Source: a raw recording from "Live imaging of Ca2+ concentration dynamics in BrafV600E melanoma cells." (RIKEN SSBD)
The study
The authors ask what triggers Ca2+ transients in mouse tumour cells, which they use as a proxy for prostaglandin E2 secretion. The archive holds intravital two-photon movies, whole-mouse bioluminescence and recordings of cultured cells.

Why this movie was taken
It is one of a series of 3-minute recordings of parental or Tbxa2r-knockout (no thromboxane A2 receptor) melanoma cells, taken in sequence in each of six dishes as medium and then thromboxane receptor agonists were added. This is a parental dish ("WT2" in the file name) at the medium-only control step. The moment of addition is not recorded; it is inferred to be around the start. Cells are serum-starved and express GCaMP6s; wide-field, 40x. Left: GCaMP6s in grey, brighter when cytosolic Ca2+ rises, fixed contrast, gamma 0.7. Right: dF/F of the same field, black (0) through red and yellow to white (1 or more). F is each pixel's 20th percentile over the movie; field-wide brightness changes were subtracted. Movement and focus shifts also appear in dF/F; a rise lasting the whole movie does not. 19 frames, about 10 s apart (4 s exposure), 0 to 180 s; 0.568 µm per pixel; binned 5 x 5 and lightly smoothed.

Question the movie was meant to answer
What does the Ca2+ signal of parental cells do when only medium is added?

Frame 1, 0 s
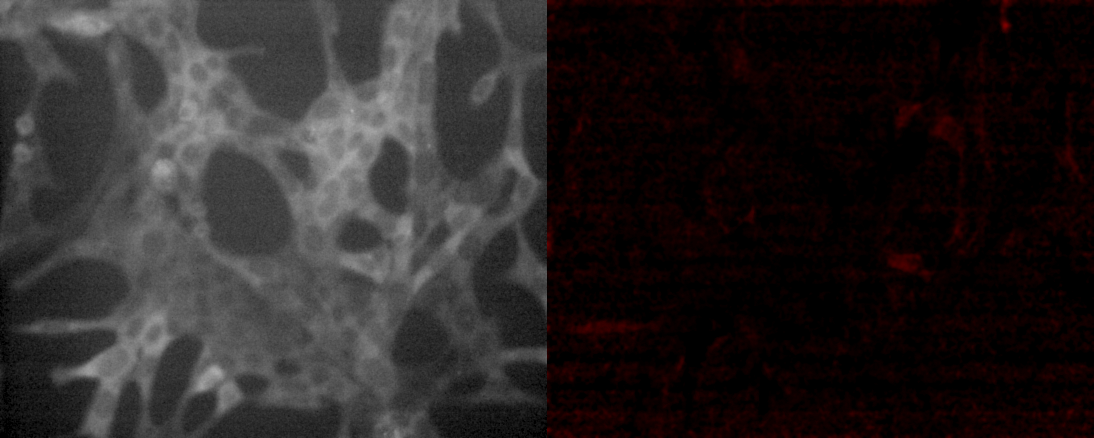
These are BrafV600E mouse melanoma cells, joined into a sheet with strands and spindle-shaped extensions around cell-free gaps. GCaMP6s fills their cytoplasm and leaves many nuclei as darker ovals, so it reports cytosolic Ca2+. Resting cells keep that Ca2+ low by pumping it out or into the ER. In other cells, the thromboxane A2 receptor couples through Gq to phospholipase C (PMC2681257), and the resulting IP3 releases ER Ca2+. Raised Ca2+ can activate cytosolic phospholipase A2, which frees arachidonic acid for prostaglandin synthesis, hence its use here as a proxy for PGE2 secretion. In MDCK epithelial cells, Ca2+ transients do trigger PGE2 discharge, though only about one in ten does so detectably (PMC10945702).

These parental cells have the receptor but should receive only medium. The control therefore asks how much Ca2+ activity arises spontaneously or from the disturbance of adding fluid, for instance through shear or released ATP, which many cultured cells release when medium is moved (PMC5610203).

At this moment most of the population sits near its own baseline, with dF/F almost black. A few patches, over cells bordering the small gaps right of centre and along a thin process at the left edge, are modestly raised. They may be small transients in progress, but one frame cannot show whether they are rising or falling, and slight movement or focus drift could look the same. The brighter rounded cells in the grey image show little dF/F, so their brightness probably reflects thickness or sensor expression more than a transient.

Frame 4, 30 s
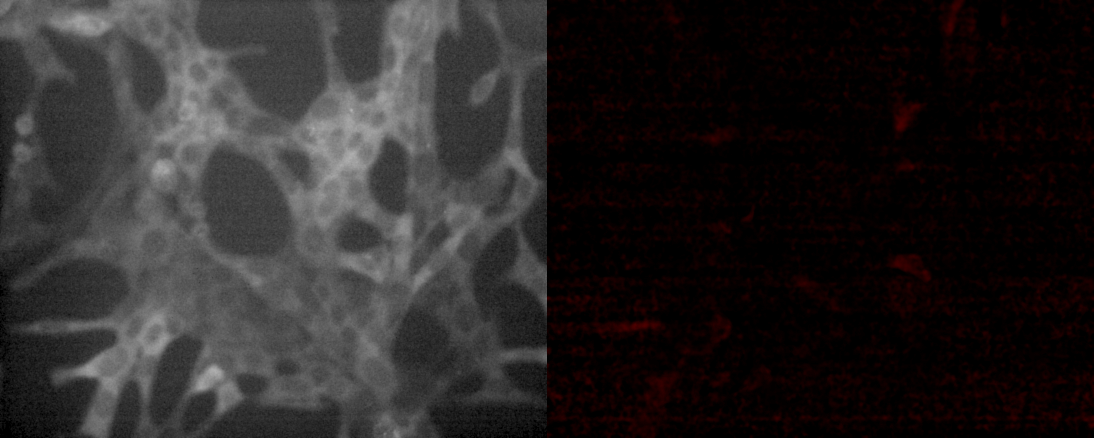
One cell on the lower edge of the small gap right of centre produces a modest Ca2+ transient. Its dF/F is already raised at 0 s, roughly doubles by 10 s, stays high at 20 s and has fallen to about a third of its peak by 30 s. The signal fills one wedge-shaped cell body and stays in place as it rises and falls, which favours a cytosolic Ca2+ rise over movement.

A rise and recovery over tens of seconds would fit a brief release from the ER, perhaps with some entry, cleared by SERCA and plasma-membrane pumps, though the source cannot be told from this signal. The adjoining cells show no clear wave, so any ATP or IP3 spreading from it was probably too little to recruit them.

Far from it, a small cell at the tip of a slit-like gap in the lower left of the sheet gives a weaker transient in the same seconds, raised at 10 s, highest at 20 s and fading by 30 s. Two distant cells rising together could share a trigger such as fluid movement, but two cells are too few to separate that from coincidence.

A further cell, above the neighbouring gap, stays weakly raised. The thin rims seen at 0 s vanished within 10 s and were probably movement. The rest of the sheet stays near baseline: no population-wide response to medium so far.

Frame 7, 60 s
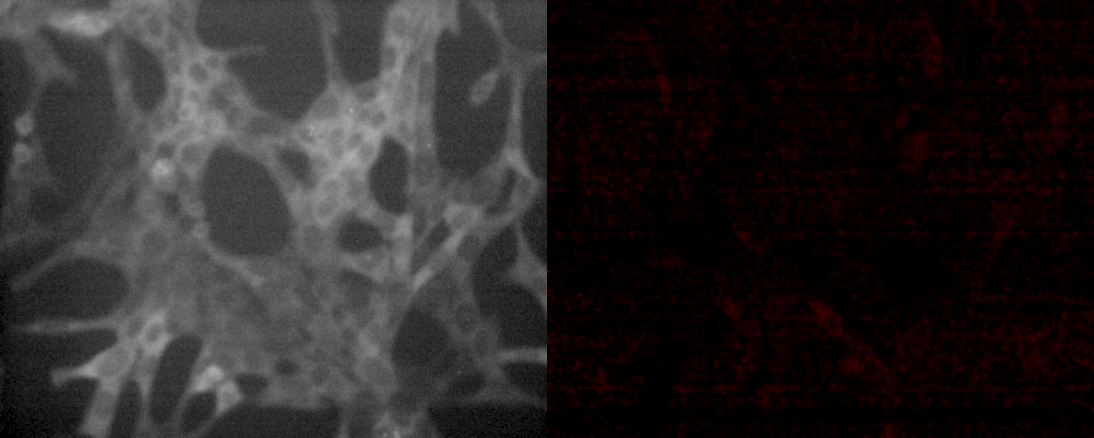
A different cell, in the confluent sheet below the large central gap, fires a brief Ca2+ transient similar in size to the first cell's, while that first cell is back at baseline by 40 s. The new cell is barely raised at 40 s, peaks along its elongated body at 50 s and has lost just over half of its rise by 60 s, so its transient is briefer than the first. Such a rise would again fit a short ER release or entry that pumps quickly clear, though frames 10 s apart may miss the true peak.

At 60 s a faint streak continues along the same diagonal, past where the body lit up. It may be late Ca2+ in the cell's process or weak spread to a neighbour, but it is too close to background to call a wave. The cell above the right-hand gap fades to near background, while a neighbour just below it rises weakly at 50 and 60 s.

With separate cells firing at different times and most of the sheet quiet, the activity looks sporadic and cell-autonomous rather than a shared response to medium, although a delayed effect of adding fluid is not excluded.

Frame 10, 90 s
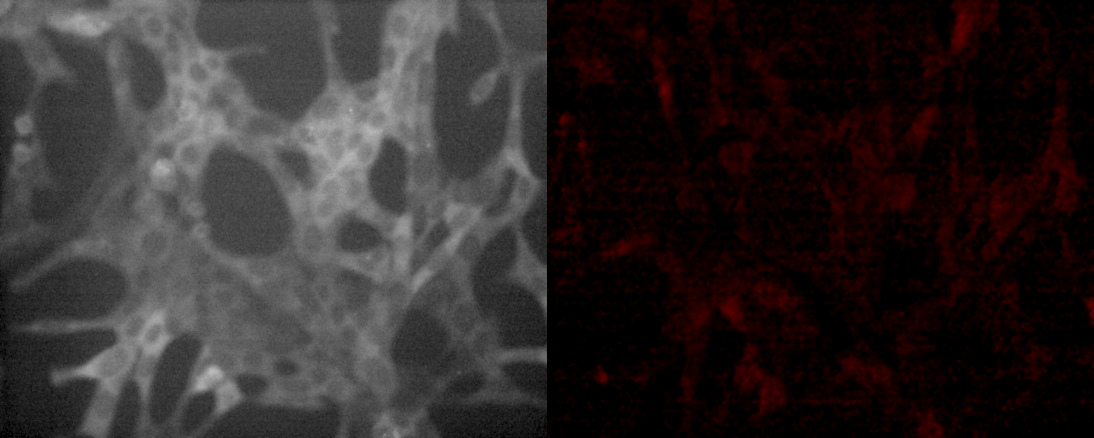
Several cells now show weak Ca2+ rises at overlapping times, rather than one cell firing sharply. The clearest is in the confluent sheet below and left of the central gap: a small patch, faint since 50 to 60 s, peaks at 80 s with a curved band beside it, and by 90 s a broader neighbouring area is weakly raised. A compact patch at the far end of the earlier diagonal streak is highest at 70 s, so weak spread from the cell that fired at 50 s is possible. Bright cells near the lower edge are raised from 70 s, and cells in the upper-right strand climb through 90 s.

At 90 s many other cells rise slightly together, including those around the right-hand gaps. The grey image also brightens overall in steps at 70 and 90 s, to about a tenth above its earlier level, but the cell-free gaps brighten as well. A shared Ca2+ rise, perhaps to slowly spreading ATP or a delayed effect of fluid, would do this through out-of-focus haze, and dF/F, with the common change subtracted, would partly hide it. A change in illumination or background would look the same. A focus shift is less likely, because the cells are as sharp as before.

No front travels from cell to cell. The earlier transients still look sporadic and cell-autonomous, but a weak shared component cannot be excluded.

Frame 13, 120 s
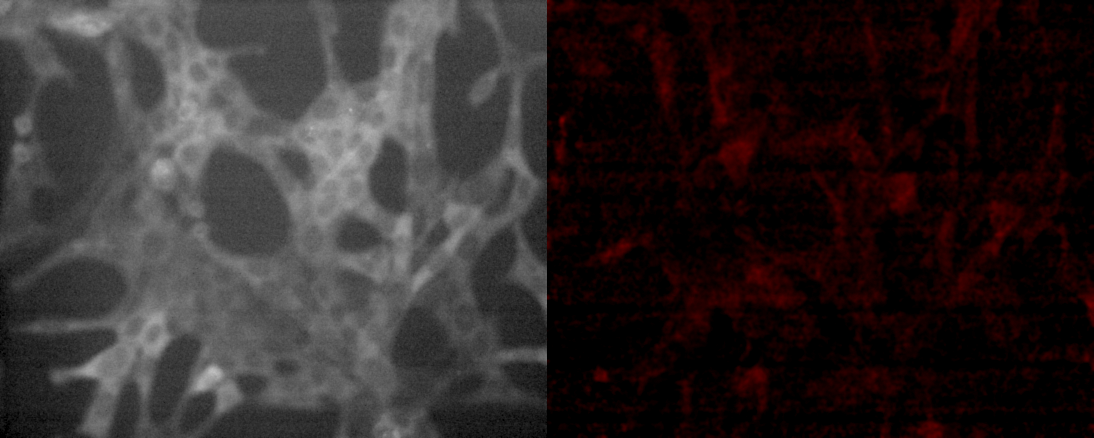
Individual cells drift into slow, shallow Ca2+ rises at different times, and none fires sharply like the cell at 50 s. The clearest lies between the central and right-hand gaps: weakly raised at 90 and 100 s, it strengthens through 110 and 120 s as one compact cell-shaped block. A cell at the upper left of the central gap dims slightly at 100 s, then climbs to 120 s. Meanwhile the patch low in the confluent sheet fades after 100 s and the upper-right strand weakens. Of two bright cells near the lower edge, one falls back while its neighbour climbs to 110 s.

This turnover shows that much of the weak activity since 90 s belongs to individual cells, because a change in lighting or focus would move them together. Slow leak or IP3-driven ER release slightly outpacing the pumps is one guess. The overall brightness stays near its 90 s level, so any shared rise is not building further. Thin lines along the gap edges and strands still look like movement or slight focus drift. No front links the cells, and no strong shared response to medium appears.

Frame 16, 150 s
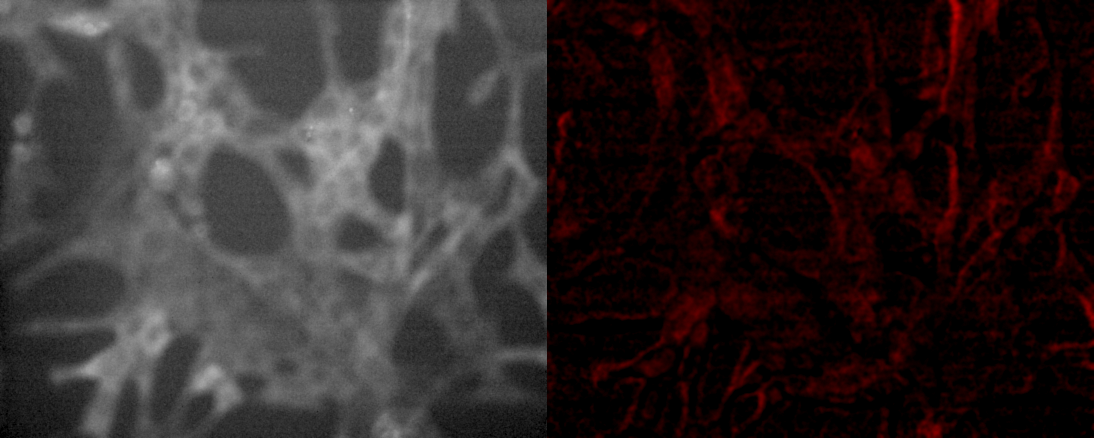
Ca2+ starts to rise sharply in a long, thin process running down the upper-right strand toward the right-hand gap. Its upper end brightens at 130 and 140 s, and by 150 s it is bright, with the part beside the gap rising too. The 140 s frame is still in good focus and shows the process as a newly bright line in the grey image, so this is a local Ca2+ transient and not only blur. ER release or entry at one end, spreading along the process, is one possibility.

Elsewhere cells keep to shallow, slow rises. The compact cell between the central and right-hand gaps is highest at 130 s and declines a little by 150 s, still raised. A smaller cell just above it, which began to rise at the same time near 90 s, keeps climbing to 150 s. Their common start argues against one handing the signal to the other. The cell at the upper left of the central gap fades after 120 s, while the strand above it rises.

A thin crescent beside the small rounded cells left of the central gap peaks at 140 s and shrinks by 150 s. It lit weakly in the same place at 10 and 20 s, so it is probably a flattened cell or process active again.

At 150 s nuclei and borders blur and thin outlines appear across dF/F, so the widespread increase in that frame is largely defocus and not a delayed response to medium.

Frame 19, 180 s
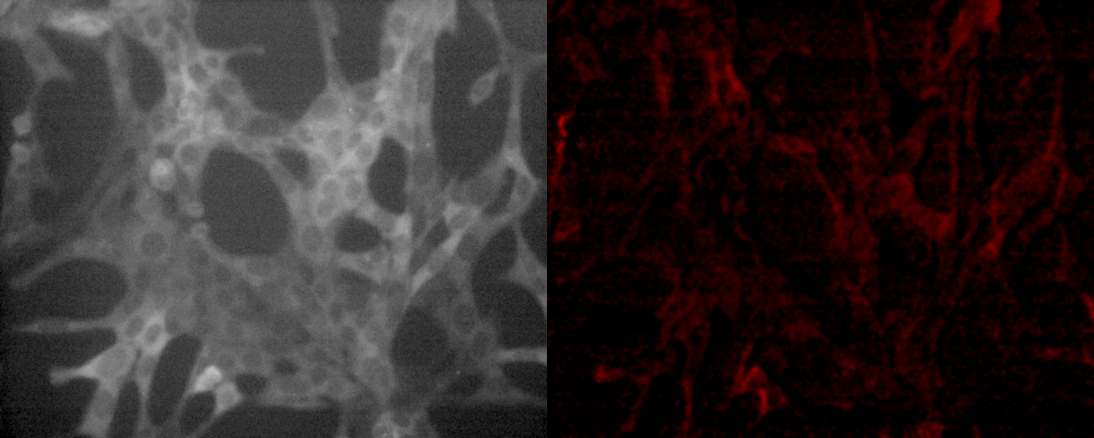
The long process in the upper-right strand fires along its whole visible length, the strongest Ca2+ transient of the recording. At 160 s it is a continuous bright line of about 130 µm, reaching from the top of the strand to the lower end of the right-hand gap, and by 170 s most of the signal is gone. Focus at 160 s matches that at 140 s, when most of this length was dim, so a real cytosolic Ca2+ rise is far likelier than refocusing. Its upper end peaked at 150 s and its middle and lower parts at 160 s, as expected if Ca2+ release spread along it at roughly 10 µm per second, although the lower part was already raised at 150 s while the middle was not. Two aligned processes firing in succession would look similar.

Where the process ends, a wedge of cytoplasm between the two right-hand gaps rises at 160 s, peaks at 170 s and stays raised at 180 s beside the compact cell, which has remained raised. The process may have recruited the wedge through gap junctions or ATP, but one meeting point is weak evidence. At the top of the strand another cell body is high at 160 and 170 s and lower at 180 s. Bright cells near the lower edge rise again at 170 and 180 s, although outlines left by a slightly changed focus make weak late signals uncertain.

Over 3 minutes, parental cells in medium show sporadic activity, mostly weak with a few clear local transients, and no strong synchronized response. Whether they respond to agonist is not tested here.

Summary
These BrafV600E melanoma cells keep cytosolic Ca2+ low with pumps that export it or return it to the ER. GCaMP6s brightens when release or entry briefly outruns clearance. In other cells, thromboxane receptors raise Ca2+ through Gq and IP3, and Ca2+ can promote prostaglandin synthesis.

In medium, most of the sheet stayed near baseline early on. One cell below the small right-hand gap rose from 0 to 10 s and had largely recovered by 30 s, while a small cell in the lower left rose more weakly at 10 to 20 s. A cell in the confluent sheet fired at 50 s, had lost just over half of its rise by 60 s and was near baseline by 70 s. From 70 s, several cells rose weakly at different times, including a compact cell between the central and right-hand gaps that was raised from 90 s to the end. The strongest event came late: a thin process of about 130 µm in the upper-right strand brightened at its upper end from 130 to 150 s, lit along its whole length at 160 s and had mostly faded by 170 s. A wedge of cytoplasm at its lower end rose from 160 s and stayed raised.

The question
Parental cells in medium show sporadic Ca2+ rises in single cells or small groups, mostly weak, with no strong synchronized transient and no wave crossing the sheet. The movie answers this partly. The quiet frames at 40 and 60 s and the local transients at 0 to 30 s, 50 s and 140 to 170 s are the clearest evidence. The overall brightness rose by about a tenth between 60 and 90 s and stayed up, in cell-free gaps too; a weak shared Ca2+ rise or a change in illumination or background would both do this, and dF/F removes most of it. The frame at 150 s is defocused, and changed focus afterwards makes weak late rises hard to score. Without a recorded addition time or a baseline from this dish, medium-evoked activity cannot be separated from spontaneous activity. Two sister parental dishes recorded before any addition also show strong local rises, so addition is not needed for such events.

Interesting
1. Ca2+ rises along a very long process and then in the cytoplasm at its end, suggesting Ca2+ signals can travel along strands between distant parts of the sheet. Confidence is high that the process fired, since it was sharp and bright at 160 s in the same focus as at 140 s, and low on direction and on whether it recruited the wedge. Imaging at 1 s or faster, a membrane marker to trace the process, and gap-junction blockers or apyrase could test this.

2. Cells show two kinetics: brief transients, as at 50 s and 160 s, and slow rises, such as the compact cell's from 90 s onward. They may reflect rapid ER release versus slow leak or entry. Confidence is moderate that the time courses differ, low on cause. Faster imaging with a Ca2+-insensitive reference, Ca2+-free medium and IP3-receptor or store-operated-entry blockers could test this.

3. Few of these rises may lead to PGE2 secretion. In MDCK cells, discharge was switch-like, with a Ca2+ threshold, and followed only about one transient in ten (PMC10945702). Confidence is low for melanoma cells, whose threshold is unknown. A PKA or cAMP reporter in neighbouring cells, imaged with GCaMP6s, would show which transients release PGE2.

